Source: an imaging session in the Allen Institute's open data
# In one mouse, VIP cells in higher visual areas change what they respond to over about ten minutes

A mouse watched moving dots for fifty minutes. Most showings filled the screen, but one in five was only a small patch. At first, the VIP interneurons of the anteromedial visual area (AM) responded strongly to the patch and hardly at all to the full screen. Half an hour later that response had gone, and most mildly preferred the full screen. Over the same minutes, VIP cells in the anterolateral area (AL) went from barely responding to the full screen to being its strongest responders. Those in primary visual cortex (V1) kept the same preference throughout. The stimuli had not changed, and the mouse had no task.

VIP cells are often treated as a single arousal signal broadcast across cortex. These cells did share such a signal. On top of it, each area's cells had their own relation to vision and to the recent past.

## The circuit and the experiment

VIP cells are inhibitory neurons named for the vasoactive intestinal peptide they contain. Other work shows that they mainly inhibit somatostatin interneurons, which inhibit pyramidal cells and also inhibit VIP cells in return. Active VIP cells therefore tend to release pyramidal cells from inhibition. In V1 they are recruited by locomotion and by faint gratings, and suppressed by strong gratings (Millman and colleagues, 2020, PMC7591255).

This Allen Institute OpenScope session followed the calcium indicator GCaMP6f in the VIP cells of one six-month-old male mouse, head-fixed on a running disc. Four areas were imaged together, each at two depths between about 150 and 245 µm, in layer 2/3. There were 81 distinct, clearly active cells: 29 in V1, 14 in AL, 20 in AM and 18 in the rostrolateral area (RL).

The mouse saw twelve minutes of small gratings at different positions, then two minutes each of full-screen gratings, grey screen and black screen. Then came 2,024 showings of bright dots on black, each lasting one second, with half-second gaps. In 396 showings a central patch, about an eighth as wide as the full field, appeared alone. The rest were wide fields, either uniform or containing a patch that moved in a different direction. The lone patch was thus at once smaller, rarer and darker overall than the wide field.

Activity is given as percent change in fluorescence (ΔF/F). A response is the change from just before a showing, and ± marks a standard error across trials. Stray screen light confirmed that stimulus and imaging times agreed to within one frame, about 0.1 s. Each area is represented by one small site, so "AM cells" means the cells at that site in this mouse.

## 1. AM cells begin by favouring the lone patch, then reverse

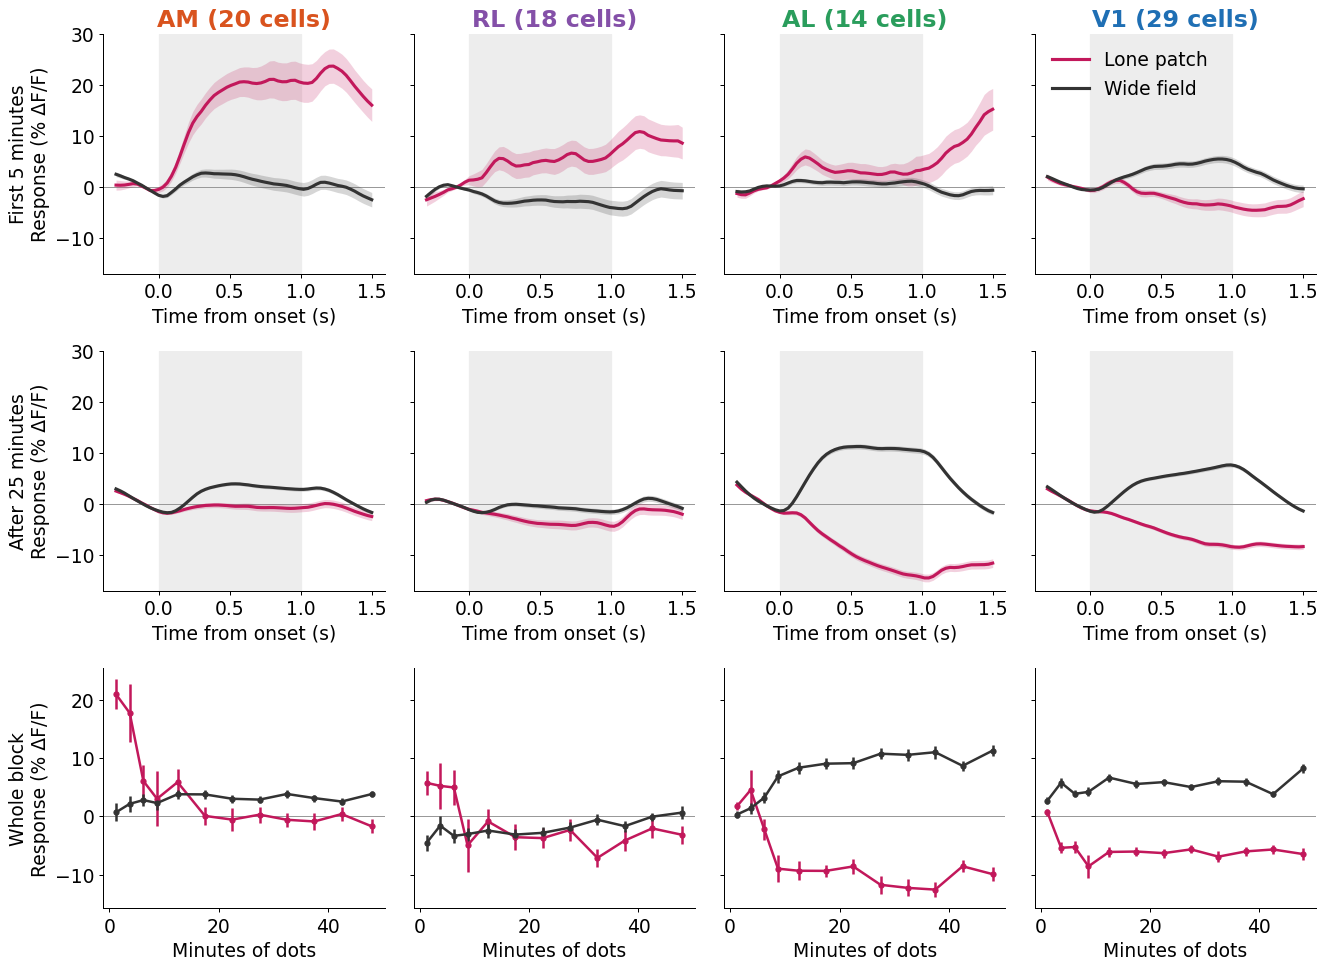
The upper two rows show each area's mean response early and late, with the stimulus period shaded. The bottom row follows those responses through the fifty minutes.

In the first five minutes, AM cells rose by 19.3% for the lone patch, over 26 showings, and 1.4% for the wide field. After 25 minutes the values were −0.5% and 3.3%, so the reversal was mostly a loss of the patch response. Eighteen of the 20 cells favoured the patch early, and only three did late. The preference decayed with a time constant of about 6 minutes (95% interval, 4 to 10) and changed sign near minute 12. Both depths showed the reversal.

RL cells showed a weaker version, with 14 of 18 favouring the patch early and six late. V1 cells favoured the wide field even in the first five minutes, 4.3% against −2.3%, and the gap then widened. Negative values largely reflect the decay of activity left by the preceding wide field.

Behaviour does not explain the reversal. With the mouse still, AM cells gave 17.6% to the patch and 0.8% to the wide field early, and −1.0% and 2.3% late. The change survived allowing for pupil size, gaze and background fluorescence. The pupil widened during the nearly dark patch trials by a similar amount early and late, 40% and 34%. AM cells did lose some overall vigour, perhaps partly through drifting focus: their resting fluorescence dimmed by about a tenth, and their activity during movement fell by more than half. But a uniform loss of signal cannot reverse a preference, and their wide-field response did not shrink.

The cells could be responding to the patch or to the absence of the expected wide field. In the first five minutes the same patch within a surround gave only 3%, and steady darkness held AM cells at about 5% in the still mouse, so neither patch nor darkness was enough. The positions that best excited these cells lay far from the patch, which favours absence. On the other side, RL and AL cells rose again when the patch vanished, which suggests that the patch itself was seen. The sequence had no blank trials to settle the matter.

In trained mice, VIP cells are driven by novel images and ramp up when a familiar image is omitted (Garrett and colleagues, 2020, PMC7043888). My guess is that AM cells receive a signal for an unusual event, and that it fades as lone patches become ordinary. A small-stimulus response that habituates, and that a surround suppresses, would also fit.

## 2. AL cells take minutes to start responding

AL cells barely responded to the wide field in the first five minutes, at 0.9%. After 25 minutes they gave 10.5%. All 14 cells shifted towards the wide field, and the separation between wide field and patch grew with a time constant of about 8 minutes. The growth held when the mouse was still, from −0.3% to 8.1%.

Average activity moved in opposite directions in the two areas. In the still mouse it climbed from −0.5% to 8.7% in AL and fell from 9.7% to 3.8% in AM, in step with AM's general loss of vigour. In V1 it stayed at 3%. A single brain-wide change in alertness would not readily produce all three.

One possible mechanism is slow escape from inhibition. Wide-field motion may at first drive somatostatin cells hard enough to hold AL's VIP cells down, until that drive adapts. Interneurons in V1 are known to show both weakening and strengthening forms of adaptation, though over seconds (Heintz and colleagues, 2022, PMC8873261). Somatostatin cells were not recorded here. The eye was also adjusting to a darker display, which could contribute to the slow changes in both areas.

## 3. AM cells surge most when the screen fills, and AL cells rebound when gratings end

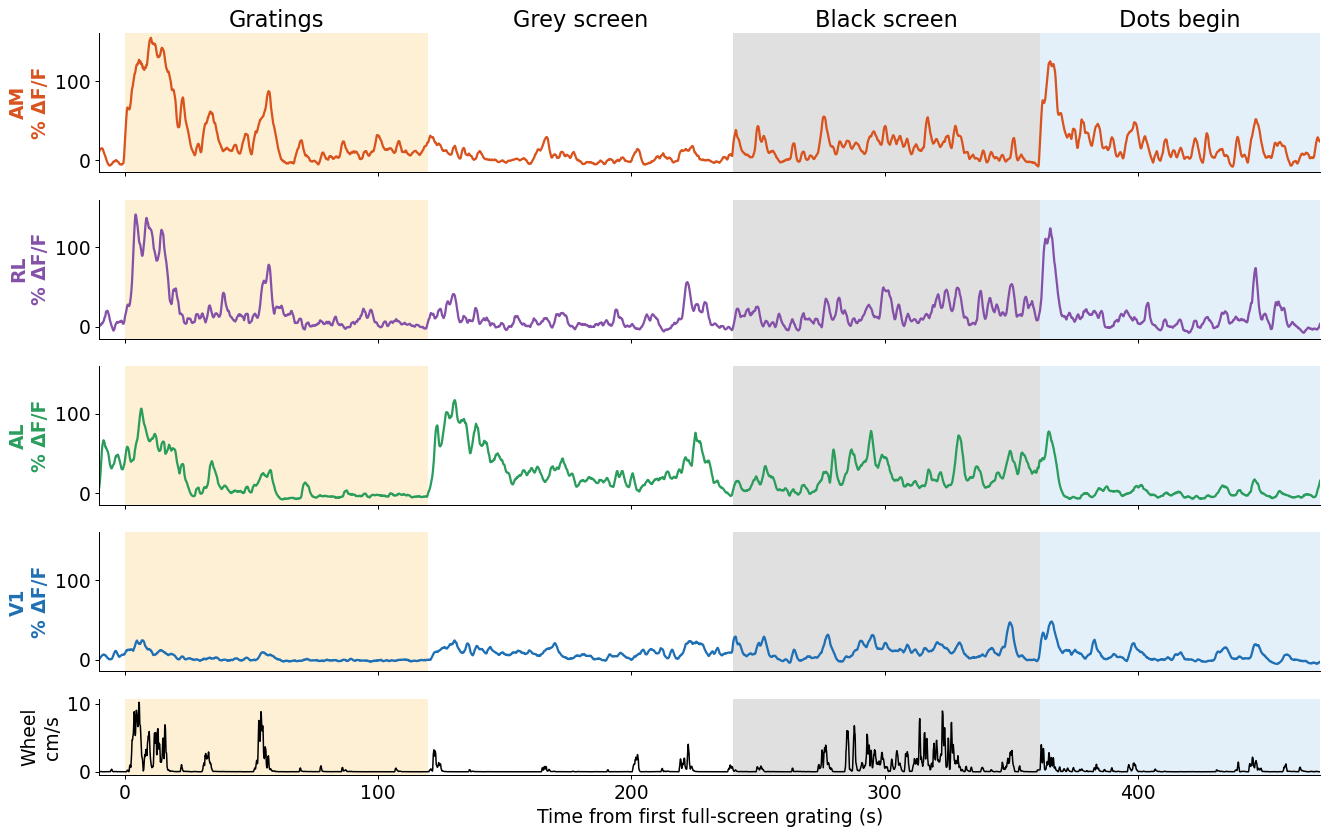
The changes between stimulus blocks also separate the areas. In the first 20 seconds of full-screen gratings, AM cells averaged 115%, their highest sustained activity of the session. The mouse moved at that moment, but other 20-second stretches with at least as much movement averaged only 27%, or 35% in the session's first 25 minutes. RL cells surged too, to 87%, and AL cells reached 64%. V1 cells managed 12%, half their usual level for that much movement. By the second minute of gratings, AM had fallen to about 10%. It surged again, to 83%, in the first ten seconds of dots, and RL followed closely at 71%. Not every change had this effect: AM stayed below 20% when the small gratings began and when the screen went black.

AL cells fell silent as the gratings continued and the mouse settled, averaging −3% in the second minute. When the screen turned grey they rebounded to 79% over 20 seconds, while the mouse barely moved. The rebound peaked after ten seconds and lasted about thirty. AM cells averaged only 12% during it. AL cells had also risen, to 43%, in the ten-second pause after the small gratings, with the mouse still. When the dots began, they flared briefly and then shut down again.

In the still mouse, grey screen produced more activity than ongoing gratings in 28 of 29 V1 cells and 13 of 14 AL cells, but in only 5 of 20 AM cells and about a third of RL cells. The textbook suppression of VIP cells by strong gratings thus held in V1 and AL and mostly failed in AM and RL.

AL's suppression also had a location. Small gratings in a band running from the screen's centre to one side lowered AL activity by 3.0%, against a rise of 0.5% elsewhere, on trials not used to find the band. Eight of the 14 cells showed this dip, and one was strongly excited there.

These observations suggest that most AL cells have a standing drive that visual input holds in check. The long rebound could reflect inhibitory pathways left fatigued by the gratings. Each block transition happened only once, so these sizes describe single events.

## 4. AM cells prefer the opposite direction of motion

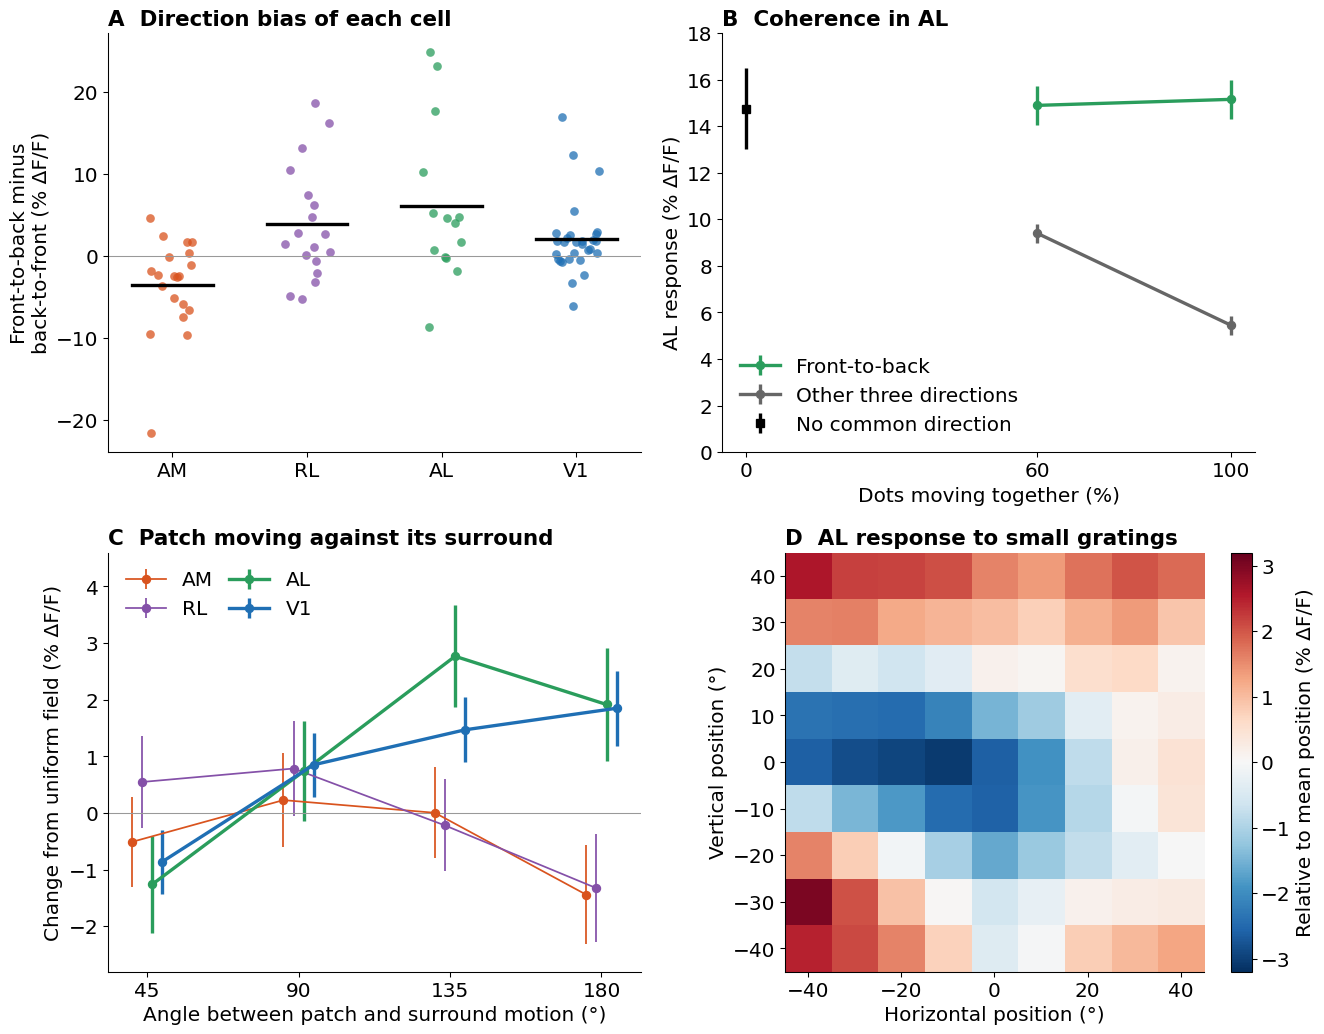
Of the 81 cells, 73 distinguished among the four main directions of wide-field motion, and 61 of these kept their best direction in separate halves of the trials. Only six preferred upward or downward motion.

Front-to-back motion is the flow a mouse sees when walking forward, identified here by the institute's usual screen convention. It was best for 17 of 28 tuned cells in V1, 9 of 13 in AL and 11 of 15 in RL. This resembles the bias that Millman and colleagues found in V1 with faint gratings. The bias is looser here, since they found it in virtually every VIP cell.

AM went the other way: 13 of its 17 tuned cells preferred back-to-front motion (panel A). The front-to-back response minus its opposite was +2.0 ± 0.5 percentage points in V1, +6.2 ± 0.8 in AL, +3.9 ± 0.7 in RL and −3.6 ± 0.6 in AM. The eyes drifted with horizontal motion, but all four signs held after allowing for this. AM's bias was also stable, at −3.7 in the first third of the dots and −3.4 in the last, even as its patch preference reversed.

The biases of AM and AL were fully present at rest, but those of V1 and RL depended largely on the mouse's own movement. Both were under one point at rest, and they reached 4.8 ± 1.2 and 9.6 ± 2.6 when it moved.

VIP cells probably inherit such biases by pooling input from nearby excitatory cells. Back-to-front motion cannot come from walking straight ahead through a stationary scene, so one guess is that this AM site favours motion caused by other things. It also looked at a higher, more off-centre part of the screen than the V1 site. Responses to coherent motion vary with visual field position (Sit and Goard, 2020, PMC7366664), so location could matter as much as area.

## 5. Orderly motion often drives the cells less than disorderly motion

Making all the dots move together did not generally strengthen responses. Averaged over directions, 34 cells responded more when 60% of the dots shared a direction than when all did, and 15 did the reverse. V1 was evenly split, nine against nine. The higher areas favoured the noisier motion by 25 cells to six.

AL shows what this means for direction preference (panel B). Dots with no common direction evoked 14.7% over 44 showings, and fully coherent front-to-back motion evoked about the same, 15.2%. Motion in the other three directions evoked 9.4% at partial coherence and 5.4% at full coherence. AL's average preference therefore consists mainly of a loss of response to the other directions, with no detectable gain over random motion.

One explanation is that coherent motion recruits inhibition onto VIP cells, which front-to-back motion escapes. Another is that the few dots moving front-to-back in a random display already saturate the excitatory input. The recording cannot separate these.

## 6. V1 and AL cells signal a patch moving against its surround

Although the lone patch did little to drive V1 cells, a patch inside a wide field mattered. The more its direction differed from the surround's, the more they responded (panel C). From a 45° difference to opposite motion, the response grew by 2.7 ± 0.5 points, ending a little under two points above the 5.9% evoked by a uniform field. The trend was positive in 28 of 29 cells and individually reliable in 14. AL cells gained 4.4 ± 0.9 points, reliably in six of 14.

The effect depended on the relation between the two directions, beyond either direction alone. It persisted in the still mouse and in both halves of the block. A 45° difference gave no more than a uniform field, so the mere presence of a patch was not enough.

AM cells showed no such gain (−0.6 ± 0.6), and RL cells a small loss (−2.0 ± 0.8) that was confined to the first half of the block. This may be geometry. The positions that best excited them lay a median 41° from the screen's centre, compared with 22° for V1 cells, while AL's suppressive band covered the centre (panel D).

With gratings, V1's VIP cells are known to fire more when centre and surround differ, and so to relieve pyramidal cells from somatostatin inhibition (Keller and colleagues, 2020, PMC7850578). The same circuit may operate here on motion direction alone. It could help a moving object stand out from its background.

## 7. A common movement signal sits on top of local partnerships

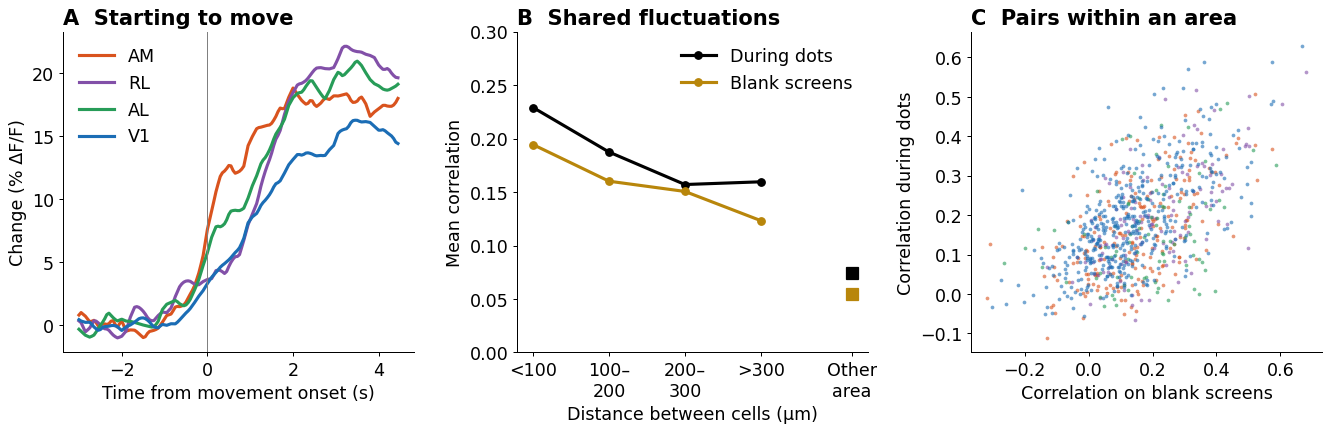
The mouse moved about a fifth of the time, mostly slowly. Movement raised activity in 72 of the 81 cells and lowered it in three. During the dots, area averages rose from 3–7% at rest to 26–39% in motion. Movement also raised activity on the black screen, and it roughly doubled V1's separation of wide field from patch. Other work in V1 attributes this drive to acetylcholine from the basal forebrain (Fu and colleagues, 2014, reviewed in PMC8867699).

The areas did not rise together (panel A). Across 96 movement onsets, AM reached half its rise at 0.1 s, V1 and AL at about 0.9 s and RL at 1.2 s. AM's lead over V1 held up against variation among cells and bouts, while the order of the other three is uncertain. The lead hints at an additional, faster motor input to AM.

Visual responses had a different pattern of timing. Excited cells in every area typically reached half height 0.2 to 0.3 s after the wide field appeared. AM cells then peaked at about 0.5 s, while V1 cells kept climbing for the whole second. Seven RL cells rose after the dots vanished, compared with four cells in the other three areas combined.

Cells also fluctuated together beyond what stimulus, movement and pupil explained (panel B). During the dots, pairs within an area correlated at 0.18 and pairs in different areas at 0.07. On blank screens, where the pupil could not be allowed for, the values were similar, 0.15 and 0.05. Nearby cells were modestly but reliably more alike: during the dots, correlation fell from 0.23 for neighbours within 100 µm to 0.16 beyond 300 µm.

Particular partnerships persisted. Across more than 800 pairs within areas, coupling on blank screens predicted coupling during the dots (panel C), with a correlation of 0.56 once area averages were set aside. It stayed near 0.5 after allowing for distance and for how strongly each cell followed its neighbours in general. Stable shared inputs, or connections among VIP cells, probably tie subsets together whether or not there is anything to see.

## What this suggests

In this mouse, movement raised VIP activity everywhere, while vision determined where and when it rose further. AM cells responded most to the start of full-screen stimulation and to the first lone patches, which may reflect novelty. AL cells flared when full-screen stimulation began and were then held down, recovering when the gratings stopped or after minutes of dots. V1 cells gave the steadiest report of the stimulus, including conflict between an object's motion and its background.

If these cells disinhibit their neighbours as they do in other studies, that release shifted from AM towards AL during roughly the first ten minutes of viewing. That consequence is a guess, since no pyramidal cells were recorded. What the session does show is that an average over the whole hour would describe neither area as it was at the start.

